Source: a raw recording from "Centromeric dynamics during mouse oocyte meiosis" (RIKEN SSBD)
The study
A collection of confocal time-lapses of mouse oocytes in meiosis, made to follow SUMO, PIAS ligases, Sgo2 and PP2A at centromeres, and centromeric cohesion.

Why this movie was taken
It is one of several similar recordings of oocytes expressing PP2A-B56-mNeonGreen, a tagged form of the phosphatase PP2A-B56 (green). H2B-mCherry marks chromosomes (magenta). No drug, knockdown or other treatment is stated, nor the mouse strain, the B56 isoform or the meiotic stage at the first frame. There is a single merged panel: a maximum projection of 10 planes 2.7 µm apart, so depth is lost and objects at different heights overlap. The field is 30 µm wide (0.068 µm per pixel) and need not show the whole cell. There are 234 frames about 4.3 min apart, from 0 to 1002 min; 11 are missing and black. Jumps of the whole field are probably the microscope re-centring on the chromosomes. Images are smoothed, gamma 0.8, with one fixed contrast per channel for this movie, so a weak channel may show mostly background. Bleaching is uncorrected. The recording was not chosen for what it shows and may be uneventful.

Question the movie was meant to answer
Where is PP2A-B56 relative to the chromosomes, and does its signal or position change over time in meiosis?

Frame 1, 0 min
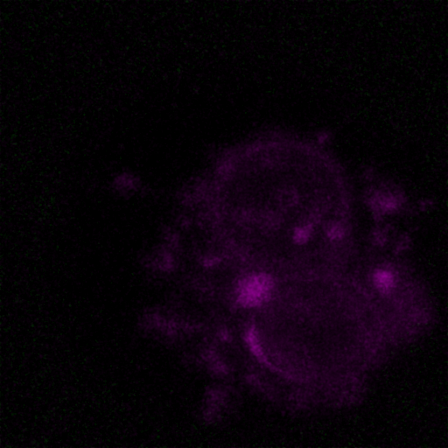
The chromosomes of this mouse oocyte appear to be still in prophase I arrest or only just leaving it, since H2B-mCherry marks decondensed chromatin rather than separate bivalents. The chromatin forms thin rims around two dark, rounded bodies about 8-9 µm across, probably nucleoli, with faint patches and a few compact bright foci nearby. The foci are probably chromocentres, clusters of pericentromeric heterochromatin. This arrangement fits a germinal vesicle.

When such oocytes resume meiosis, Cdk1 activity breaks down the germinal vesicle, the chromatin condenses into 20 bivalents, and a spindle aligns them over several hours. At anaphase I, separase cleaves Rec8 cohesin along the arms and homologues separate. In other work, Sgo2 recruits PP2A-B56 to centromeres, where it keeps Rec8 dephosphorylated and so resistant to separase during meiosis I, holding sister chromatids together until meiosis II. B56 also binds BubR1 and helps stabilise microtubule attachments.

The experiment asks when and where PP2A-B56 joins the chromosomes. At present the nucleus excludes PP2A-B56-mNeonGreen: a very faint signal lies in the surrounding cytoplasm, and almost none in the region that holds the chromatin and nucleoli. The envelope is unlabelled, but a difference kept up across its expected position suggests it is intact. The tagged phosphatase is therefore being made, at a low level, but has no access to the chromatin or is exported from the nucleus.

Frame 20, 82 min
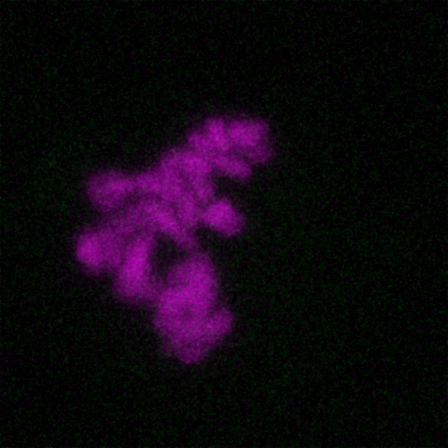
The oocyte has resumed meiosis: its nucleus has been dismantled and its chromatin is condensing into chromosomes. The chromatin rims around both presumed nucleoli persist at 34 min and are gone by 39 min.

PP2A-B56-mNeonGreen reports the breakdown directly. Excluded from the nucleus until 30 min, at 34 min it fills a sharp-edged, rounded space about 24 µm wide that contains all the chromatin, and is more than ten times brighter there than in the cytoplasm. That space is probably the germinal vesicle, with a barrier that now lets the phosphatase in but still holds it. Import or binding inside probably concentrates it, since simple leakage should only even out the two sides; easier access to a nucleoplasm free of organelles could contribute. By 39 min the edge is blurred, and by 47 min most of the pool has dispersed, so the envelope probably opens fully between 34 and 43 min. Active Cdk1 would dissolve nucleoli and envelope and, with condensin, drive compaction.

The chromatin draws together into one mass, most compact at 56 min, then opens by 82 min into a looser cluster of stubby bodies. These are probably bivalents becoming distinct, perhaps moved apart by microtubules growing around them; overlap prevents counting 20. H2B-mCherry brightens mainly because the same histones are packed more densely, though continued expression could contribute.

A single weak PP2A-B56 focus lies on the chromatin at 39-47 min and then fades. No set of centromeric foci forms by 82 min.

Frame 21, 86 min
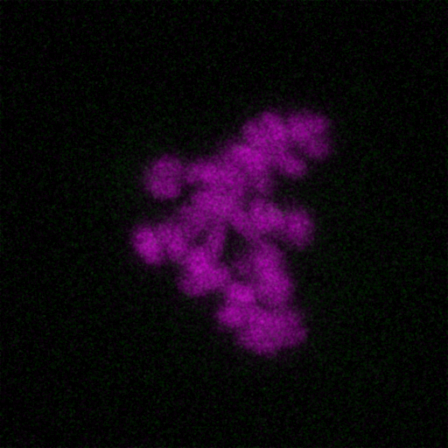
The bivalents continue to become distinct within a cluster that is not spreading, which fits early prometaphase. The whole group keeps nearly the same extent, about 13 by 16 µm, but the chromatin inside it is better resolved. One rounded body about 2.5-3 µm across is now almost free of its neighbours at the edge, gaps have opened or changed shape in the middle, and the lower mass divides into several lobes. Ongoing condensin-driven compaction would shorten the bivalents and expose gaps between them, while early microtubules probably jostle and turn them. Rotation or a change in overlap within the projection could also account for part of this in only 4 min. The shared displacement of the cluster is probably re-centring or drift, not chromosome transport.

No metaphase plate or clear spindle axis has formed. PP2A-B56-mNeonGreen still shows no centromeric foci, so any pool recruited by Sgo2 or BubR1 remains below detection here.

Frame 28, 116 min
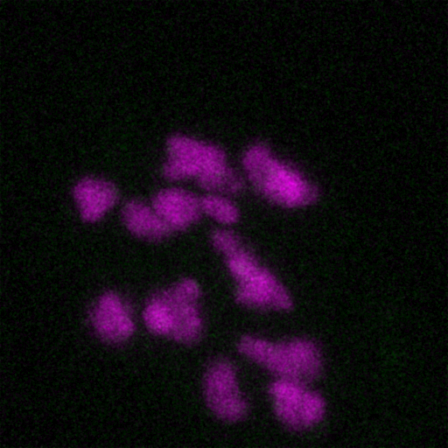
The bivalents are now spreading apart and becoming individually distinct, so the oocyte has moved further into prometaphase I. The group stays crowded until 95 min, then opens by 103 min and remains open; the densest part separates last, between 112 and 116 min. It now spans about 17 by 20 µm, with roughly eleven separable chromatin bodies. Twenty bivalents are expected, so several must still overlap or touch.

Because the bodies move apart relative to one another, re-centring cannot explain this, although some rotation may contribute. A growing microtubule mass probably pushes them outward: in other mouse oocyte work, bivalents move to the surface of an acentriolar microtubule ball before forming a belt around the spindle. The chromatin-poor gaps inside the group fit that, but microtubules are unlabelled and no plate has formed. Sharper outlines suggest continuing compaction.

PP2A-B56-mNeonGreen begins to show a few very faint foci on the chromosomes, at 108-116 min. They are close to the noise and sit on only some bodies, so the phosphatase is probably just starting to bind. A strong centromeric pool is absent even on well-separated chromosomes, so overlap is not what hides one.

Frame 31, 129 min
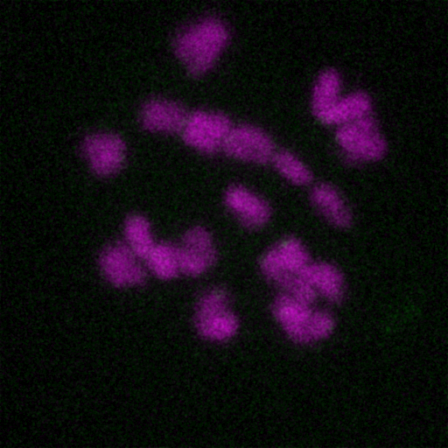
The bivalents keep moving apart, and nearly every one can now be resolved, so the oocyte is still in prometaphase I, with no plate yet. The group has grown from about 17 by 20 to 21 by 22 µm. The elongated central mass splits by 120 min, one bivalent breaks free at the edge by 125 min, and by 129 min five bodies form an arc. I count roughly 18-20 bodies, close to the expected 20, although touching bivalents make this approximate. The widening, chromatin-poor interior fits outward pushing by an expanding microtubule ball. Whether the arc is an early part of a belt or chance alignment in projection is unclear.

PP2A-B56-mNeonGreen is now gathering in faint foci on the chromosomes: about a dozen are detectable at 125 min, half of them clearly above background, and several sit at bivalent ends, where the terminal mouse centromeres should lie. Sgo2 or BubR1 could be recruiting it, but the foci are weak and most bivalents still lack one. A weak diffuse patch away from the chromosomes, already hinted at by 116 min, is unidentified.

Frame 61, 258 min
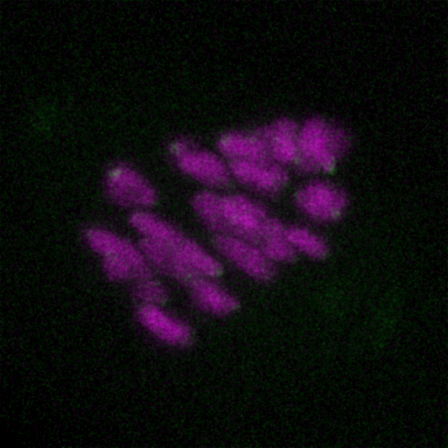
The bivalents are biorienting and congressing: late prometaphase I, approaching metaphase I. From 172 min many become slender and lie roughly parallel, as expected when homologous kinetochores are pulled toward opposite poles while chiasmata and arm cohesion resist. Outlying bivalents persist until 215 min but have joined the group by 237 min. By 258 min they form a broad, staggered band across their shared axis, still looser than a tight plate; some rounder bodies may be tilted or not yet stretched.

PP2A-B56-mNeonGreen gathers steadily at bivalent tips while they stretch. By 185 min about sixteen foci stand clear of background, and by 215 min rows of them line bivalent ends, on both pole-facing sides as the band forms, where terminal mouse centromeres should lie. Sgo2 or BubR1 could recruit it. Cytoplasmic signal does not rise over this time, so better detection from rising expression alone is unlikely; some tips remain unmarked. The chromosomes as a whole also begin to carry a faint diffuse signal.

The unidentified diffuse patch now has a counterpart across the chromosomes. They lie about 27 µm apart along the bivalent axis, so they are probably PP2A-B56 near the two spindle poles.

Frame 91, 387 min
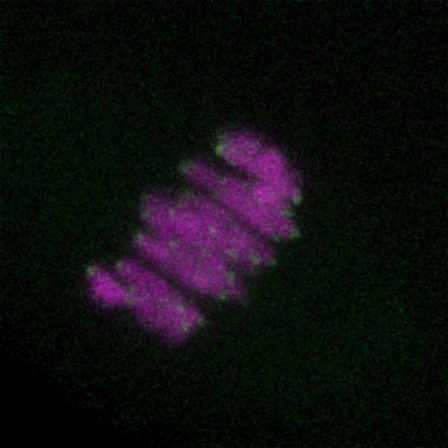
The bivalents have congressed into a metaphase I plate. The chromosomes occupied about 15 µm along the presumed spindle axis at 258 min and now occupy about 10 µm, with most tightening done by 344 min; the ends of the plate still rearrange and it remains somewhat ragged. Many bivalents look long and parallel, as expected when bioriented homologues are under tension while arm cohesion and chiasmata hold. No homologue sets have separated, so there is no sign of anaphase I.

PP2A-B56-mNeonGreen marks many bivalent tips on both pole-facing sides, and relative to H2B it is densest at those outer ends, which strengthens the centromeric assignment. Sgo2-bound phosphatase protecting Rec8 and BubR1-bound phosphatase would both sit there. A second, diffuse pool now coats whole chromosomes: chromosomal signal relative to H2B rises about threefold from 258 to 387 min, while the cytoplasm brightens by only about a fifth, so the chromosomes are recruiting it. In mitotic cells Cdk1 promotes PP2A-B56 binding to the chromosome scaffold RepoMan (PMC4703885), a candidate here. The presumed polar patches persist faintly.

Diffuse PP2A-B56 signal ends beside one end of the plate from about 280 min, probably at the oocyte cortex. Spindle movement or re-centring could have brought this edge into view.

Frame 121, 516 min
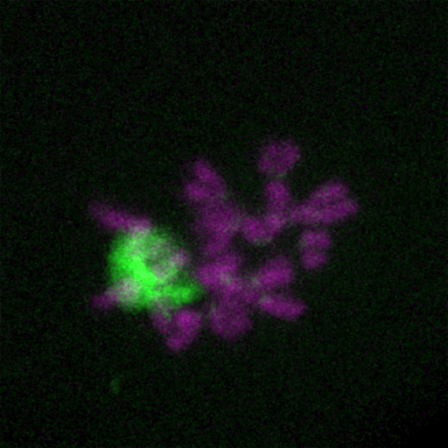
The oocyte has completed anaphase I and is moving toward meiosis II. The plate still holds at 439 min, stretches from about 10 to 14 µm at 443 min, and by 447 min two sets lie with their centres about 18 µm apart, so separase has probably removed arm cohesin by about 443 min.

PP2A-B56-mNeonGreen redistributes at once. Foci stay at the leading, poleward ends of the separating chromosomes at 443-447 min and on the set left in view to 464 min, so some presumed centromeric phosphatase survives the cut. The chromosome-wide coat meanwhile drops to about a third of its metaphase level relative to H2B by 482-494 min, and foci become sparse. In mitotic cells falling Cdk1 releases PP2A-B56 from RepoMan (PMC4703885), and in oocytes most Sgo2 leaves pericentromeres at meiosis I exit (PMC12436617).

Between the sets, a faint haze at 447 min becomes by 452 min a band of some 25 puncta about 15 µm long, across the separation axis, probably on central-spindle microtubules. In mitotic cells PP2A-B56 binds KIF4A there and opposes Aurora B. By 473-495 min the signal is a bright body 5-6 µm wide, probably the midbody, implying furrow closure and polar-body extrusion, though membranes are unlabelled.

The set left in view is compact at 473-490 min and by 516 min has opened into distinct, often two-lobed chromosomes, probably sister pairs in the oocyte's prometaphase II; rotation may add to the spread. Foci reappear on them from about 503 min. The midbody's overlap with them may be projection.

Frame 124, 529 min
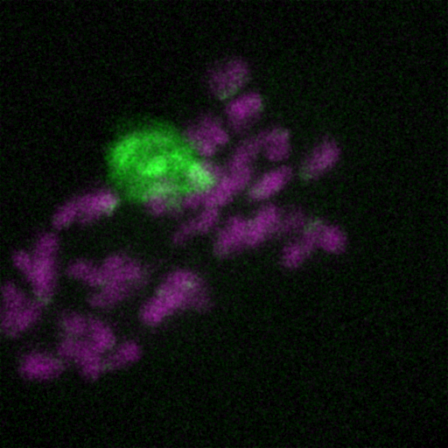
The oocyte appears to remain in the transition into meiosis II, with condensed chromosomes and no nuclei reforming. The chromosomes near the presumed midbody come apart further: several slender bodies lie roughly parallel by 525 min and are better separated at 529 min. Microtubules of a forming meiosis II spindle could push and orient them, but turning of the group could produce the same view.

A second chromosome group appears at 525 min and moves further into view by 529 min. Because the midbody shifts little between 520 and 525 min, simple lateral re-centring does not explain this; rotation or a depth change probably does. It may be the other homologue set, so my earlier assignment of the visible set to the oocyte is now uncertain. I count only about 20 bodies in total, so one dispersed set is also possible.

PP2A-B56-mNeonGreen persists in the midbody, whose bright bar gives way to a rounder, partly hollow body about 7 µm wide, perhaps bundled microtubules seen more end-on. About ten foci are clear on the chromosomes, in both groups, many at their tips, so presumed centromeric phosphatase is present as they enter meiosis II. The diffuse chromosomal coat is still weak.

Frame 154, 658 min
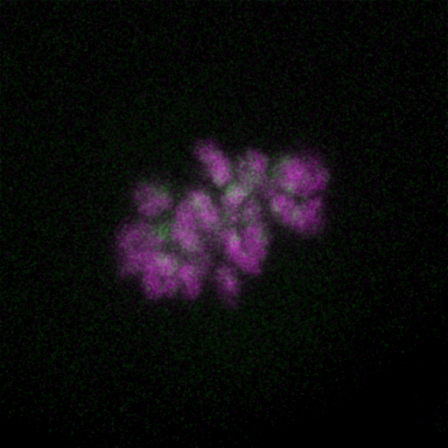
The oocyte's likely set of chromosomes is in prometaphase II and gathering toward a meiosis II plate. By 550 min chromosomes lie on both sides of the PP2A-B56-rich midbody, which supports two homologue sets and makes my alternative of one dispersed set unlikely. The midbody still carries strong signal at 593 min as it leaves the field, so its absence now does not mean PP2A-B56 was lost.

The followed set resolves into roughly 20 bodies and alternates between an open ring or rosette about 15 µm wide (550-563, 589-598, 624 min) and a narrower band (572-585, 606 min). A belt of sister pairs around a turning spindle, seen end-on and then side-on, would explain this better than repeated scattering. At 658 min it is a ragged band about 15 by 9-10 µm. No sister separation is evident.

PP2A-B56-mNeonGreen returns strongly to the chromosomes. In the ring and rosette, most show a focus, usually at the end facing the middle, where terminal centromeres gathered by the forming spindle should lie. The diffuse coat also rebuilds: chromosomal signal relative to H2B roughly triples from 529 to 658 min, while nearby cytoplasm does not brighten. Returning Cdk1 activity could restore RepoMan binding, and Sgo2 is known to be re-recruited as oocytes enter metaphase II (PMC12436617); neither is reported here.

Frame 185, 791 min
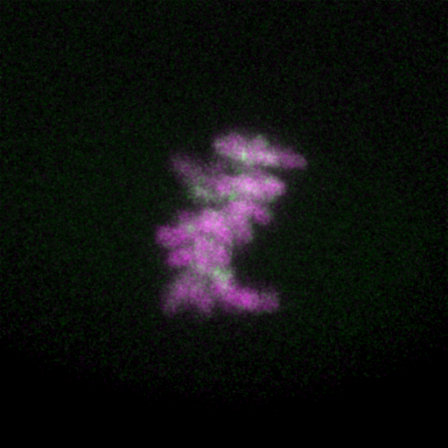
The oocyte's sister-chromatid pairs are biorienting and congressing in meiosis II, approaching metaphase II. The group first loosens again by 701 min, so the gathering I saw at 658 min was not yet stable congression, unless a turn opened the view. By 722 min the stubby bodies have become slender and roughly parallel, and by 791 min they form a narrower but staggered plate about 12 µm long. Spindle forces pulling sisters toward opposite poles while centromeric Rec8 resists would produce this, although turning to a side view probably contributes. I see no sister separation, so no anaphase II.

PP2A-B56-mNeonGreen is bright at chromosome tips by 679-701 min, then lies mainly within the plate, including a spot where two chromosome arms meet at its end. In metaphase I it was densest at pole-facing tips; relative to H2B it is now densest along the equator and weaker on projecting arms. This fits mouse terminal centromeres: sisters joined at the equator, with arms trailing poleward. The diffuse coat keeps growing and marks every chromosome, with signal relative to H2B nearly twice its metaphase I peak, so much of the label is not centromeric. Whether it guards Rec8 is doubtful: in other oocyte work pericentromeric cohesin is not robustly protected at metaphase II (PMC12436617). Stabilising attachments is another possible role.

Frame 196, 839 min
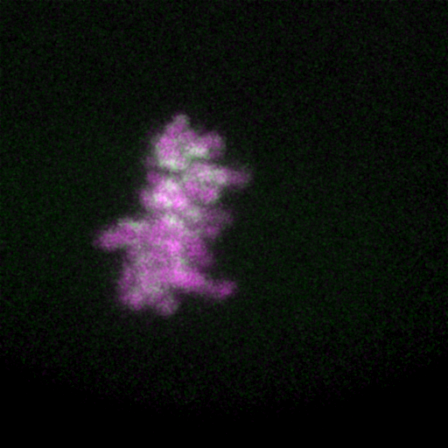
The oocyte's sister-chromatid pairs remain joined while the meiosis II plate realigns, so the cell is still in late prometaphase II or ragged metaphase II. Until 821 min one half of the plate is offset toward one presumed pole; by 830-839 min the halves line up better, in a band about 13 µm long. Kinetochore pulling and forces on the arms probably keep repositioning pairs, although spindle rotation could straighten the view. Arms still project on both sides, one near the plate's end throughout. No two sister sets separate. Eggs normally wait at metaphase II because Emi2 restrains the APC/C, but this short stay cannot demonstrate that arrest.

PP2A-B56-mNeonGreen marks the vertex of a V-shaped chromosome at 800 min and bright foci within the plate at 817-821 min. The V supports signal where sister arms meet, near the centromere. By 839 min the foci look less distinct, but the chromosomes as a group lose nothing: their signal relative to H2B stays high and steady, with the equator richer than the arms. Tilt and overlap probably blur the foci into the chromosome-wide coat.

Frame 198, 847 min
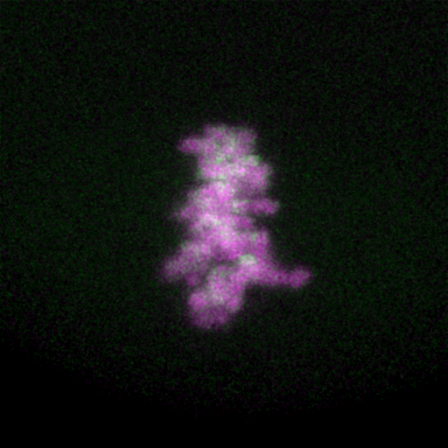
The oocyte's sister-chromatid pairs stay together as the meiosis II plate keeps adjusting, so it is still late prometaphase II or a ragged metaphase II. The plate remains about 13-14 µm long, while its two halves now lie more nearly on one line, continuing the realignment seen by 839 min. Pairs probably shift as kinetochore pulling is rebalanced, though a small turn of the spindle could produce the same view. Chromosome arms still project from both faces, the longest near one end, and a narrow gap has opened beside its base. The gap does not divide the plate into two poleward sets, so this is not anaphase II.

PP2A-B56-mNeonGreen forms a clear focus about 1 µm wide beside the base of that long arm, above a diffuse coat that covers all the chromosomes and thins along projecting arms. The focus fits a centromeric pool near the equator. A tilt bringing the centromere into clearer view is as plausible as new recruitment, since the total relative to H2B has not changed.

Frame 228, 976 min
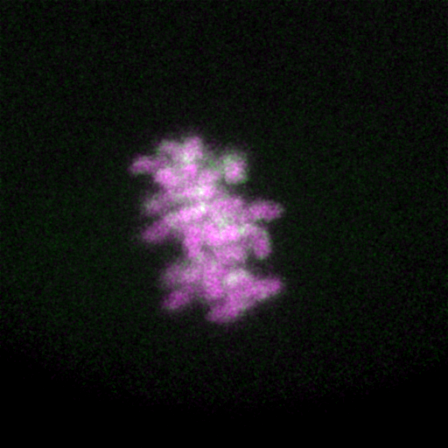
The oocyte's sister-chromatid pairs stay joined in meiosis II, but the plate loosens instead of tightening further. It remains a narrow, rough band until 912 min, then by 933-955 min widens, with slender chromosomes lying side by side and V-shaped ones splayed at one end. A gap in the middle at 955 min is largely filled by 976 min, and no two sets move poleward, so this was not anaphase II. The plate has probably tilted, exposing a ring-like arrangement with arms trailing outward, though pairs shifting on spindle microtubules could contribute. About three hours without sister separation since 791 min fits Emi2-dependent metaphase II arrest better than before, without proving it.

PP2A-B56-mNeonGreen coats all the chromosomes strongly, still richer toward the equator than on the projecting arms, with brighter foci within the plate, some bordering the 955 min gap, and beside a rounded body now near one end, perhaps a chromosome seen end-on. Relative to H2B the chromosomal signal is nearly flat over this period, so recruitment has levelled off. Inner foci suit centromeres, but not every pair can be scored.

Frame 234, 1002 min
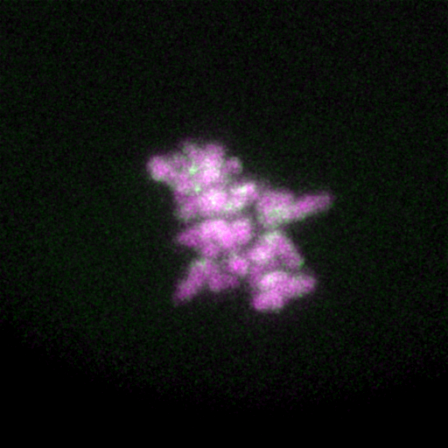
The oocyte's sister-chromatid pairs remain in meiosis II, and their plate keeps loosening and turning. The plate stays tilted and stepped, with near-parallel chromosomes through 993 min. By 1002 min it has become a broader, more open group about 12 by 11-12 µm, with narrow clefts between chromosomes. Further tilting probably exposes these spaces, although microtubule forces could also be shifting pairs. The main cleft is clear only in this final frame and does not divide two poleward sets, so I cannot call anaphase II. More than three hours without clear sister separation still fits metaphase II arrest.

PP2A-B56-mNeonGreen still coats every chromosome at a steady level relative to H2B. Above that coat it marks the vertex of a splayed chromosome at 989 min and the base of its long arm at 993 min, then dims there. By 998-1002 min small foci lie among the chromosomes at one end of the plate. Both positions suit centromeres; tilt and noise could explain the changing brightness of single foci. The movie ends with PP2A-B56 abundant on the chromosomes and sisters still joined, but in other work phosphatase at metaphase II does not by itself mean that Rec8 is protected (PMC12436617).

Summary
In oocyte meiosis, cohesin holds chromosomes together until it is cut in two steps. At anaphase I arm cohesin goes, while PP2A-B56 recruited by Sgo2 is known to protect centromeric Rec8 for meiosis II. This oocyte began with decondensed chromatin in a nucleus that excluded PP2A-B56. At 34 min the phosphatase abruptly filled the nucleus, then dispersed as the germinal vesicle broke down (34-43 min) and the chromatin condensed. By 129 min 18-20 bivalents had spread, probably on a growing microtubule ball. They stretched from 172 min and formed a ragged metaphase I plate by about 344-387 min. Homologues separated between 439 and 447 min, and PP2A-B56 gathered between them, then in a presumed midbody.

The chromosomes stayed condensed and opened into often two-lobed bodies by 516 min, as expected for sister pairs entering meiosis II without interphase. They formed a rough plate by 791 min, which was still shifting, and probably tilting, at 1002 min. No second anaphase was seen, which fits metaphase II arrest but does not prove it.

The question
Yes, largely. PP2A-B56-mNeonGreen is excluded from the nucleus at first and enters it in a brief burst at 34-43 min. Faint chromosomal foci appear at about 108-125 min and are clear at many bivalent tips by 185-215 min, later on both pole-facing sides. From about 250 min a diffuse coat also grows over whole chromosomes. At anaphase I some tip foci persist to 464 min, but the chromosomal signal relative to H2B falls about threefold by 482-494 min, while the central spindle brightens. Foci return from about 503 min, and the coat then climbs to about twice its metaphase I peak, levelling off by about 820-850 min. In meiosis II the signal is densest at the equator, with foci where sister arms meet. Chromosomal gain outpaces the cytoplasm, which only about doubles from 125 to 1002 min, so rising expression alone cannot explain it. Bleaching is uncorrected, and without a centromere marker centromeric placement is inferred.

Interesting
1. The nucleus takes up PP2A-B56 in one frame at 34 min, more than tenfold above cytoplasm, while its edge is still sharp; three other oocytes recorded the same way do so at 26-43 min. Import or retention might place the phosphatase on chromatin-bound substrates just before the envelope opens. I am confident of the event, not of the mechanism. A labelled envelope, an inert mNeonGreen import cargo and Cdk1 or export inhibitors would test it.

2. The chromosomal coat builds in metaphase I, collapses at anaphase I and returns in meiosis II, as in the other oocytes. This could follow Cdk1 activity, since Cdk1 promotes PP2A-B56 binding to RepoMan in mitotic cells (PMC4703885). I am confident of the cycle, less so of the cause. RepoMan depletion, or a B56-binding mutant, would test it.

3. PP2A-B56 moves from pole-facing tips in meiosis I to the equator in meiosis II. With terminal centromeres this could simply reflect reversed geometry. Its abundance need not mean protection, because cohesin is not robustly protected at metaphase II (PMC12436617). CENP-C and Sgo2 labelling, with Sgo2 or BubR1 depletion, would separate the pools.

4. PP2A-B56 builds a band between the homologue sets within one frame (447-452 min) and stays in the presumed midbody until it leaves view near 598 min. It might oppose Aurora B or act on KIF4A; mouse oocyte midbodies also carry a special cap (PMC10654508). I am sure of the accumulation, not of the function. Tubulin and membrane markers would help.

5. Paired diffuse patches about 27 µm apart flank the bivalents by 258 min, one visible from 116-129 min. Other oocytes show similar pairs, so spindle poles are a fair guess. Pericentrin co-imaging would test it.

